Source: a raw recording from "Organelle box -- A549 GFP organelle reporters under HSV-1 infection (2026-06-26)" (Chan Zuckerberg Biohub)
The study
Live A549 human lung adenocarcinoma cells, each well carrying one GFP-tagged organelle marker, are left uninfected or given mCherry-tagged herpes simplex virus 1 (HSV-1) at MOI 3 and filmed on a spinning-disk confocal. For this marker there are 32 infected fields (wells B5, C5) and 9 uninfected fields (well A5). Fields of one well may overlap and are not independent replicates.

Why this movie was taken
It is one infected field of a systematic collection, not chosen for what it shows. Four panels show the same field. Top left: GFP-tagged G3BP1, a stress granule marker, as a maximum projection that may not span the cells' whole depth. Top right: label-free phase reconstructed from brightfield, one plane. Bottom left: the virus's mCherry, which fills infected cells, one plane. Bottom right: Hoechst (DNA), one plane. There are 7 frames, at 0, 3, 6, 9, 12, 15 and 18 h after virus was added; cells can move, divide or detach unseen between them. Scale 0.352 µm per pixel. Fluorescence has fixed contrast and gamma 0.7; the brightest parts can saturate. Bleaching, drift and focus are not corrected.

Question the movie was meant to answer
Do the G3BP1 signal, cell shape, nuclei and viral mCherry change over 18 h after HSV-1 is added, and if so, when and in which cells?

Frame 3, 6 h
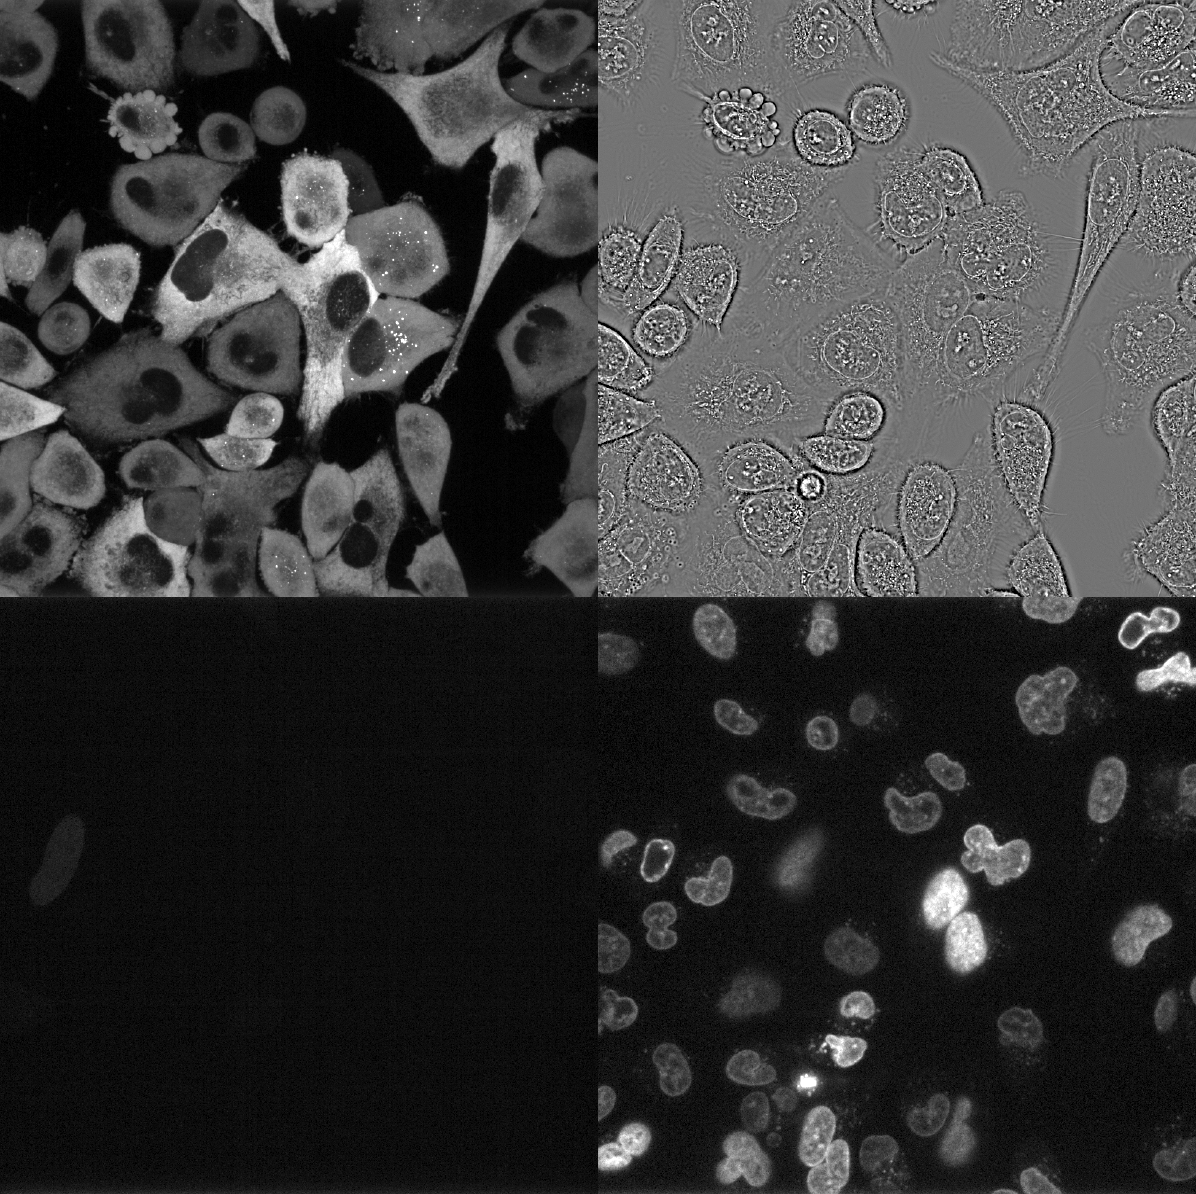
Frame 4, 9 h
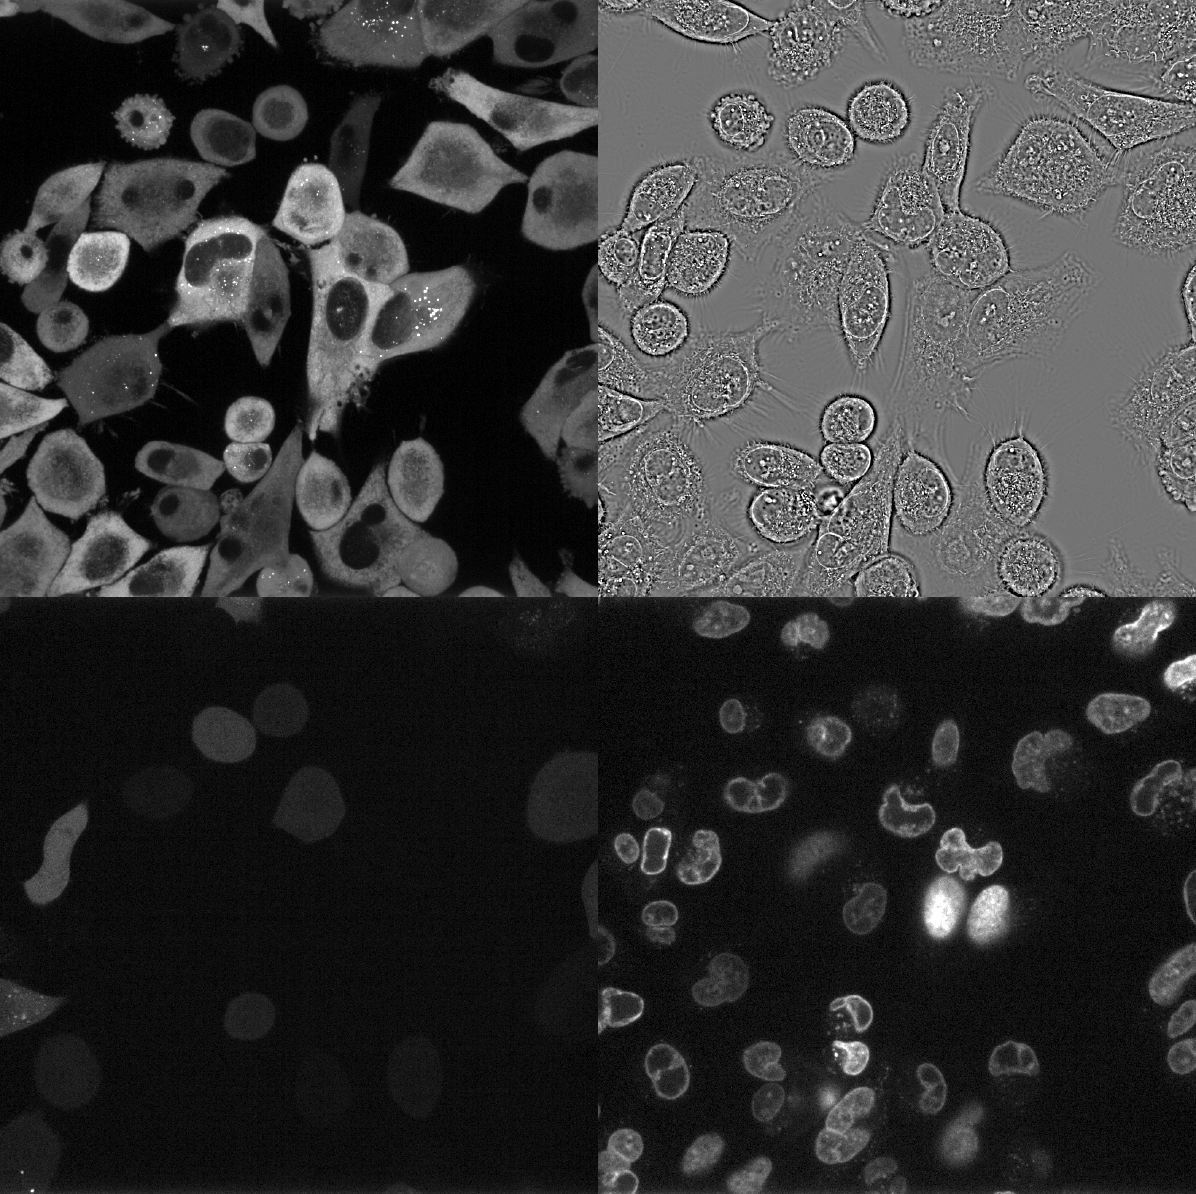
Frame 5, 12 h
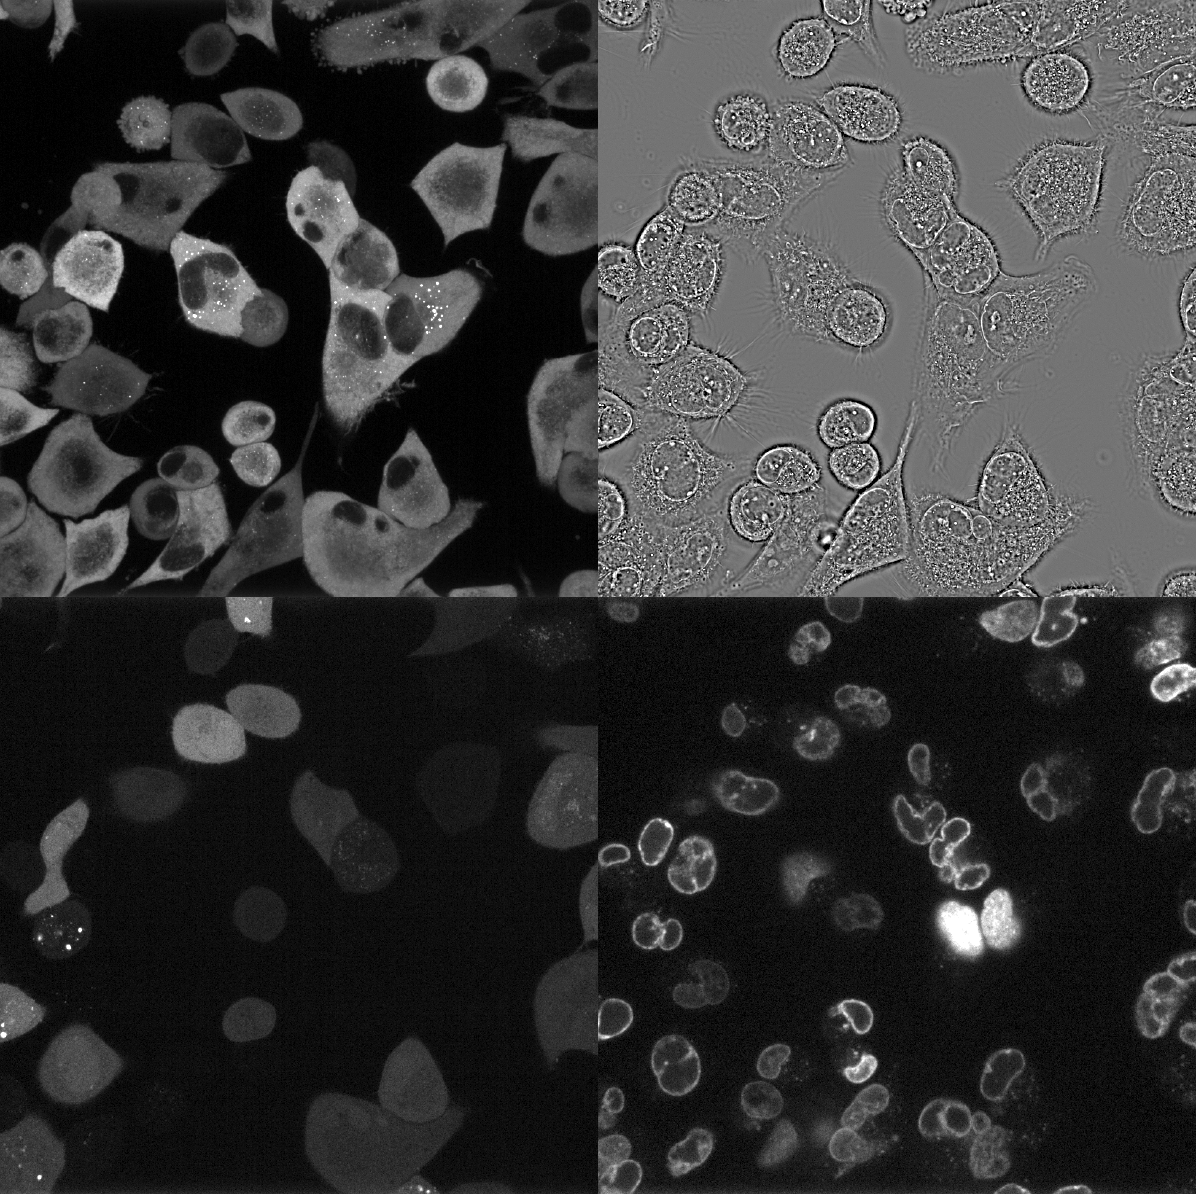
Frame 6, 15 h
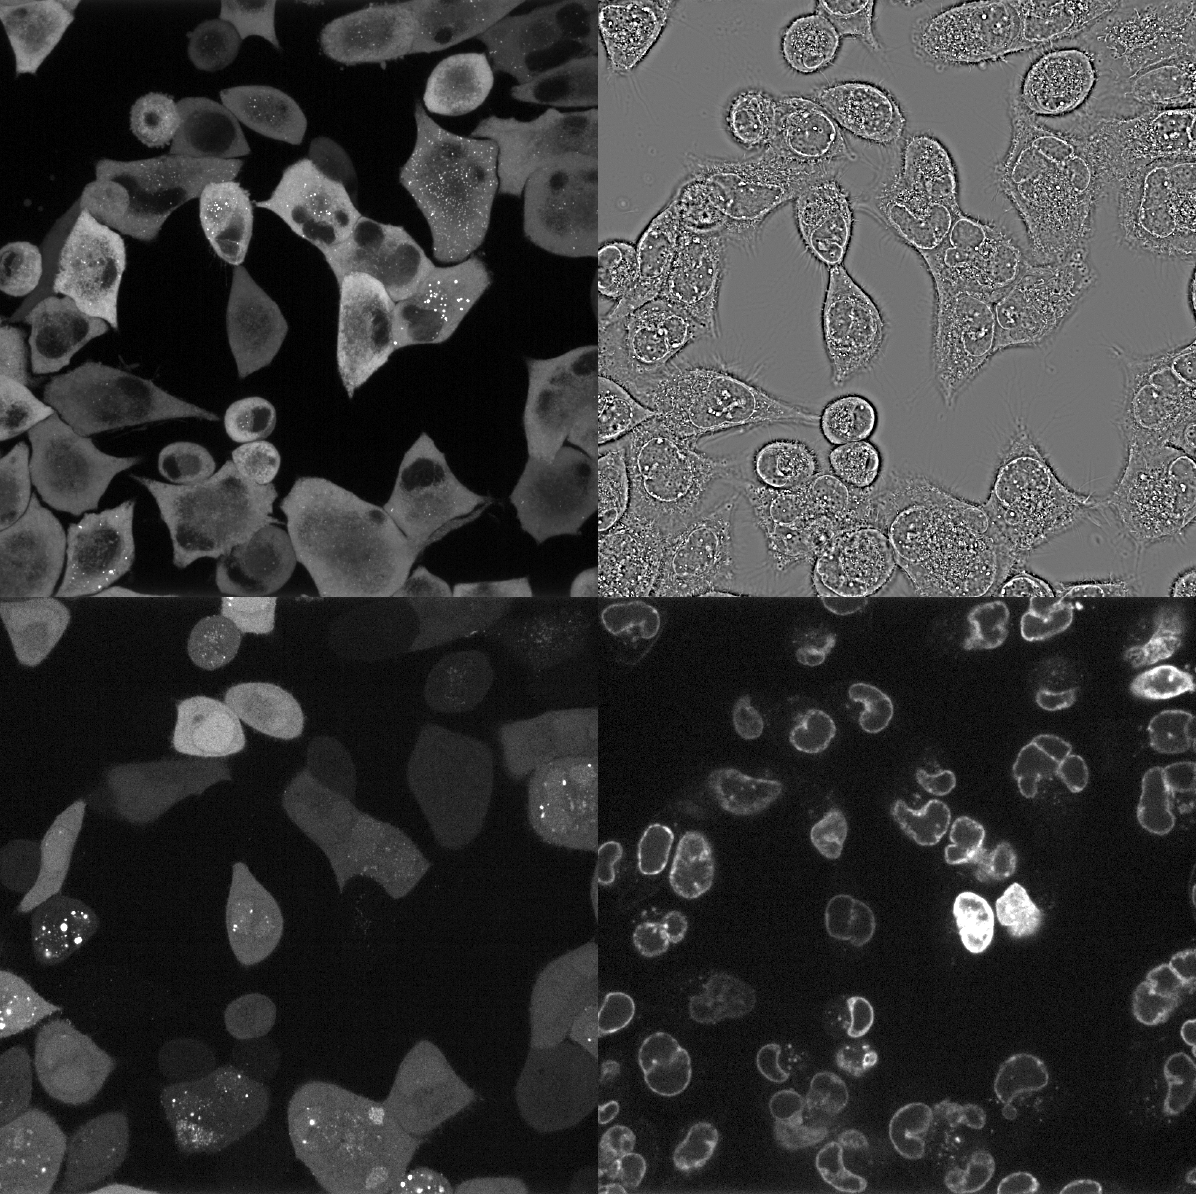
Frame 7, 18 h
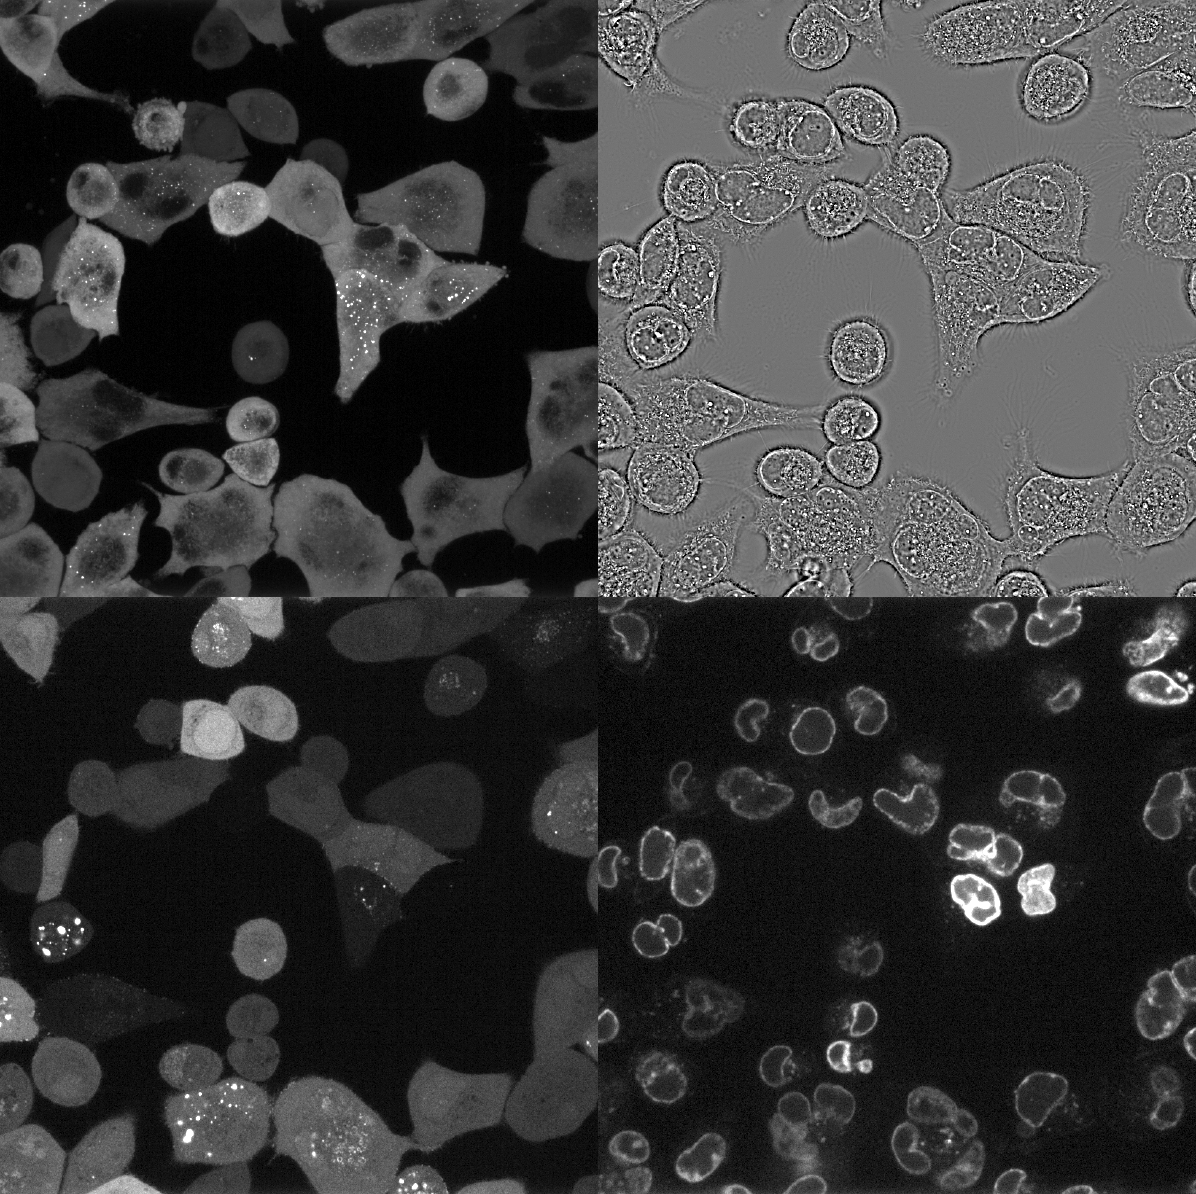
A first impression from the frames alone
Large G3BP1 puncta form as infection becomes visible in a late-infected cell. Frames: this cell stays nearly smooth beside its granule-bearing partner for hours. At 15 h its nucleus clears in patches and carries faint mCherry specks. At 18 h it fills with large puncta as weak mCherry spreads through the cytoplasm. This is the reverse of the expected order, in which viral proteins block granules as infection advances. Inference: viral RNA may trigger PKR before vhs, ICP34.5 or Us11 reach blocking levels, especially with abundant G3BP1. Granules spreading from the partner is less likely, since the partner's mCherry stays undetectable.

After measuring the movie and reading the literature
Late burst of G3BP1 granules in infected cell
One cell that became visibly infected late went, between two images 3 hours apart, from an almost even G3BP1 signal to about twenty bright granules, after its nucleus had already begun to clear and while its viral red signal was still weak; three other hand-picked infected cells look similar, but the cause is untested.

What could not be tested comes first: no readout of PKR, eIF2alpha, dsRNA or RNase L exists here, and the 3 h interval can hide granules that came and went. The population count does not show a general effect: 6 of 739 mCherry-positive cell-frames at 9-18 h were granule-positive, against 1 of 369 in uninfected wells.

The single cell is real. Beside a partner with granules from 3 h, the brighter cell stays nearly smooth to 15 h and has 19 clear cytoplasmic puncta at 18 h, against 0-1 in the three frames before. A wider outline with a lower threshold gives 13, 9, 5 and 34, so it was not empty earlier. G3BP1 brightness is stable and the field does not get sharper. Viral specks and granules do not coincide. GFP is a maximum projection that may not span the cell, and this cell contracts, so granules moving into the imaged depth remain possible.

The order is the useful part. At 12 h the nucleus is filled; at 15 h it has cleared in patches, with faint mCherry specks and no large granules; at 18 h chromatin is at the rim, mCherry is diffuse but weak, and granules are present. Three other hand-picked cells look similar: one in this field (transient), one in C5_6 and one in B5_6. Clearing precedes granules in 3 of 4; in the C5_6 cell the order is unresolved. Two of 3 other infected movies have such a cell, B5_4 has none that is clear, and the 2 uninfected movies have none. In 177 uninfected cell-frames of the target's brightness the maximum is 9 puncta; one of the other cells was not brightness-matched and one barely exceeds 9.

This is the exception. Up to 12 h all 17 granule-positive cell-frames scored in infected wells were mCherry-negative. Weak mCherry is not required either: a strongly positive multinucleate cell in B5_6 gains small puncta at 18 h.

Cause is inferred. Own-infection triggering is my best reading at about 50%, because the change follows the cell's own nuclear change. PKR is one route; RNase L bodies, made by A549 given poly(I:C), also contain G3BP1. 'Before vhs' is weak, because vhs enters with the particle.

The nearest paper opened, PMC4810271, says granules do not accumulate with HSV-1 strains F and KOS but appear late with vhs-defective virus. This virus's background is not stated. What is left as new is the within-cell order in 3 cells: a new case of a known kind.

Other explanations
1. RNase L-dependent bodies, not stress granules (about 15%): wild-type A549 given poly(I:C) make only these (PMC7008361); G3BP1 alone cannot separate them.
2. Response to neighbours or medium rather than the cell's own virus (about 15%): for: up to 12 h all 17 granule-positive cell-frames in infected wells were mCherry-negative, and the partner holds granules from 3 h with no detectable mCherry; against: the target stayed nearly smooth beside it for 12 h and changed only after its nucleus did.
3. General late stress, contraction, or granules entering the projected depth (about 25%): for: the cell contracts and GFP covers the nuclear area by 18 h; against: 511 of 514 strongly mCherry-positive cell-frames score negative, and field sharpness did not rise.
4. Fusion with, or transfer from, the partner (<5%): GFP is similar at 12 h, but mCherry stays sharply different at 18 h.
5. Bleed-through of viral specks (<3%): not coincident.
Undecided: whether weak mCherry is due to arrested translation or to late infection.

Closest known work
Nearest opened: PMC4810271 (review): granules do not accumulate with HSV-1 strains F and KOS, but form spontaneously late with vhs-defective HSV-1. Same: HSV-1, late timing. Differs: vhs-defective virus, no single-cell time course. Left as new: only the within-cell order (nuclear clearing, then G3BP1 puncta with weak reporter) in 3 cells, with a virus of unstated background.
PMC6821131 (opened): vhs limits dsRNA; vhs-null virus triggers PKR and granules in restrictive cells. Same proposed chain; mutants, mostly bulk biochemistry.
PMC12011305 (opened): without ADAR1, HSV-1 activates PKR and arrests translation late, PKR activation also shown in A549. No granule imaging in the passages read.
PMC7008361 (opened): RNase L-dependent G3BP1 bodies in A549 with poly(I:C). Same cells and marker; no HSV-1 in the passages read.
PMC11083458 (opened): vhs homologues that do not degrade mRNA induce G3BP1 granules when expressed alone. No infection.
PMC9327678 (opened): vhs-GFP HSV-1 raises phospho-PKR, no PABPC1 foci.
PMC6570482, PMC10374626 (abstract openings only): cell-to-cell variability of HSV-1 infection.
Burgess and Mohr 2018 and Finnen 2014: references only, not opened.

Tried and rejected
First detector (local median, no edge rule) gave as many puncta in uninfected as in infected fields, because it caught edges and perinuclear texture. The second (>=8 weak puncta per cell) marked about a third of control cells. Both were rejected after seeing this, so the thresholds were tuned on these movies. The strict version (contrast >0.8, >=6 px, outside nuclei, >=5 per cell) marks 1 of 543 control cell-frames but missed two visible cases (C5_6 at (300,115), B5_6 at (145,80)), so its rates are probably low. Segmentation is approximate.
Against my reading: 6/739 mCherry-positive versus 1/369 uninfected is not a clear difference; mCherry-negative cells in infected wells are more often positive (12/220 at 9-18 h) than mCherry-positive ones; weak (3/225) and strong (3/514) mCherry hardly differ; a strongly mCherry-positive multinucleate cell in B5_6 also gains many small puncta at 18 h, so late puncta are not confined to weak-mCherry cells; no clear case in B5_4. C5_6 (255,412) has only fine dots in a strongly mCherry-positive cell and was not counted.

